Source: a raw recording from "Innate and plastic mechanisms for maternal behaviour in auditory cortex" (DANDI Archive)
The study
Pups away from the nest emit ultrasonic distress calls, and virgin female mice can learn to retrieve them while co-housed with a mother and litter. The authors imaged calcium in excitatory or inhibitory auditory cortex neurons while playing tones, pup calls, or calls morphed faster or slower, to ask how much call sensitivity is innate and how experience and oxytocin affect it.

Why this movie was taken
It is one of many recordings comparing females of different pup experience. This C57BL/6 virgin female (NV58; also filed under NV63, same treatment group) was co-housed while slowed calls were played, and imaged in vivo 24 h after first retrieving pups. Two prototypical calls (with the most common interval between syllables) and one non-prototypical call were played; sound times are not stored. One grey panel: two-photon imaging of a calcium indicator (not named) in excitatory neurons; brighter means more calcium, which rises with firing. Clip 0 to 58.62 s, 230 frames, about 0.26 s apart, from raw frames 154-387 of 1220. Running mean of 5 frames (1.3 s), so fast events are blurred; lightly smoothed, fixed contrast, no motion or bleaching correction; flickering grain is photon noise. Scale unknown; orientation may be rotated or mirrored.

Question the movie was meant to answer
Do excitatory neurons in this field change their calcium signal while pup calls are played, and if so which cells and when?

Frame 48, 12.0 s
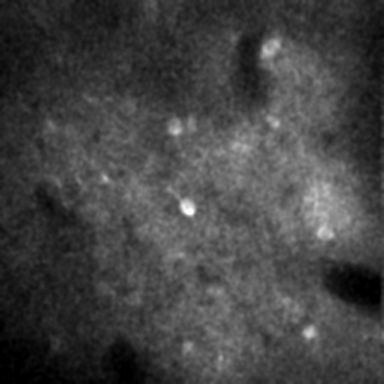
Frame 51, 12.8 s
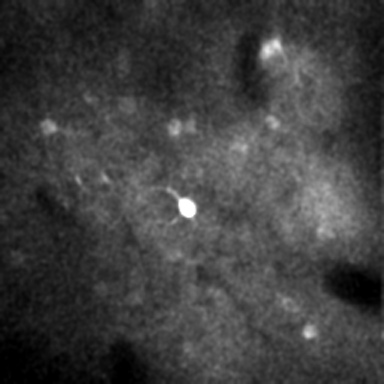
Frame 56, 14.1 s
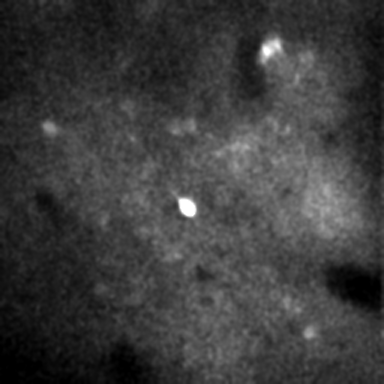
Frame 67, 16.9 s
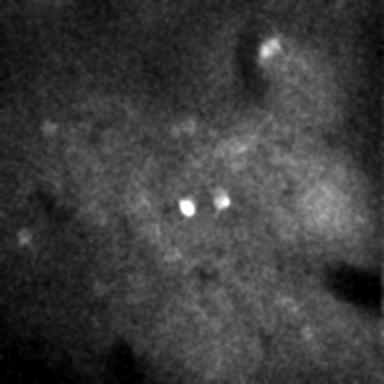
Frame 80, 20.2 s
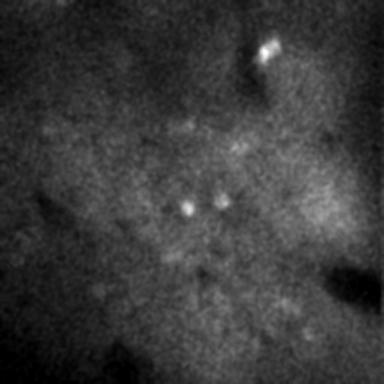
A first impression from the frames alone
Dendritic calcium accompanies the two bursts that come with shared activity, but not a later saturating burst. The central neuron's process is visible at 12.0-13.3 s and again at 48.4-49.1 s. Both episodes include other cells and a neuropil rise. At 48.4 s the process is already visible although the soma is only reaching saturation. At 53.5-55.0 s the soma is saturated again, with no neuropil-wide rise, and no comparable process is seen. At 14.8 s the soma is also still saturated with its process gone. Soma brightness alone therefore does not predict the dendritic signal. In other cortical work, dendritic calcium can depend on synaptic input coinciding with back-propagating spikes. My inference is that shared input opens this dendrite to calcium, while isolated bursts stay more somatic. A small focus shift that brings the process into the plane only in the first two episodes is the main rival.

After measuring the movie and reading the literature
Cell's branch signal is brief; gating unproven
A nerve cell's thin branch lights up only briefly when the cell body brightens, and it does so even in the burst in which it was said to stay dark, so this movie does not show that shared network activity opens the branch to calcium.

The tests that would settle this could not be run: there is no structural marker, no axial focus measure, no unaveraged frames and no sound times. What follows is limited by that.

The first reader proposed that a neuron's branch takes up calcium only when the cell fires with its surroundings. The central cell brightens near 13, 49 and 54 s. The branch was seen in the first two bursts, which came with neuropil rises, and not in the third.

The branch is real and brief. Two processes light up at 12-13.5 s and fade while the soma stays white. But the up-left branch is also present in the third burst: peak contrast 131 raw units against 136 in the second, and z 3.5 against 1.4 when its angle is fixed from the first burst. It is faint, a single event, and another direction in that profile reaches 86. The needed contrast between bursts two and three is therefore absent, or reversed.

Clipping also hid that the bursts are unequal, about 3500, 2000 and 1450 in fitted amplitude. The branch is strongest in the largest. Across held-out events in seven cells, however, scaling with soma size is only a trend (rho 0.36, p = 0.06), and 15 of 28 bursts show no detectable branch.

Neuropil does not predict the branch overall: 6 of 11 events with a neuropil rise and 7 of 17 without (partial correlation 0.02). The neighbouring cell partly goes against this: two strong bursts in flat neuropil had no branch. Gating in single cells is thus unsupported, not excluded.

The firmest finding is the fading. In 6 of 6 cells that passed a noise null and could be followed, in this movie and three others, the branch had dropped more than the soma 2-4 s after the peak; five other cells were too weak to test. One of the six differences is small (0.26 against 0.39), and choosing the angle at the burst favours a high early value.

Movement is the main rival. A jump of nearly 4 px was still relaxing in burst one, and texture and vessel sharpness differed slightly there, so focus may have enlarged that branch signal.

Display processing matters. Clipping produced the apparent equality of bursts. The 5-frame mean blurs timing by about a second but cannot create a branch or its fading over several seconds; the excerpt leaves only three strong bursts.

Slower somatic kinetics are already published (PMC6974354), and dendrites are routinely fitted with their own decay (PMC6821494). Nothing substantial remains as new. Back-propagating spikes are an inferred cause. The source paper could not be opened.

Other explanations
1. Focus or movement sets visibility: about 20% as main cause; probably contributes to the size of episode 1.
FOR: a jump of up to 3.9 px at 8.2 s was still relaxing (about 1.2 to 0.6 px) in episode 1. Vessel-edge sharpness 0.0434 in episode 1, 0.0417 and 0.0393 in episodes 2 and 3; background texture in episode 1 most like frames 38-46 (r 0.71; 0.64 with episodes 2 and 3).
AGAINST: lateral shift changes only about 0.5 px while the process fades. Axial position cannot be measured.

2. Shared input gates dendritic calcium (the first reader): about 8%.
FOR: in episode 1 the largest process signal follows the largest neuropil rise. The neighbouring cell (203,223) partly fits: process at frame 198 with +6.4% neuropil (z 7.3; this event chose the angle), weaker at 69 with +4.8% (z 1.7), none at 113 and 224 with +1.6% and 0% (z 0.2, 0.1) despite strong soma bursts.
AGAINST: episode 3. Over held-out events a process above z 2 occurs in 6 of 11 with neuropil above +3% and 7 of 17 without; rho 0.10, p = 0.61; partial with soma held constant 0.02. Small, pooled and non-independent, so it does not exclude gating in single cells.

3. Display clipping alone: certainly present, cannot by itself make the process fade.

4. Overlying process of another cell: about 2%; it joins the soma and switches on with it.

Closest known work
- PMC6974354 (opened, passages), nearest. SAME: in vivo GCaMP6s; states that rise and decay are slower in the soma than in dendrites, that soma and dendrite peaks are highly correlated, and that about 40% of somatic events attenuate, depending on amplitude and distance, before the apical tuft. DIFFERS: visual cortex layer 5, apical trunk and tuft far from the soma, no clipping. LEFT AS NEW: nothing of substance; only another area and proximal processes.
- PMC6821494 (opened, passages). SAME: most dendritic transients coincide with global events; each dendrite is fitted as deconvolved soma with its own amplitude and decay. DIFFERS: motor cortex, volumetric imaging, a task.
- PMC5504123 (opened, passages). SAME: calcium in basal dendrites depends on spike pattern and, in one cell type, on high-frequency content. DIFFERS: patch clamp in layer 5 cells.
- PMC3302831 (not opened; title and opening): time window for dendritic spikes from spike-EPSP coincidence; bears on the gating idea, not tested here.

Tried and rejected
- Claim that the brief process repeats in 4 of 5 movies: narrowed to 3 of 5 after the noise null; both measured cells of movie 130 failed it.
- Half-decay times of a check (0.5-1.3 s): not used as main evidence, because noise shortens them and the 5-frame mean limits resolution.
- Movie 124 cell (302,230) as a soma-process dissociation: dropped; its process did not exceed the null.
- Claim that the process scales with burst size: dropped to a trend (p = 0.06).
- Straight paths along the process: ranking of episodes 2 and 3 depended on the path.
- First registration failed; the replacement recovered a synthetic shift. First saturation trace used a wrong centre and was discarded.
- Could not be run: unaveraged frames, all 1220 frames, axial focus, structural marker, sound-locked analysis.

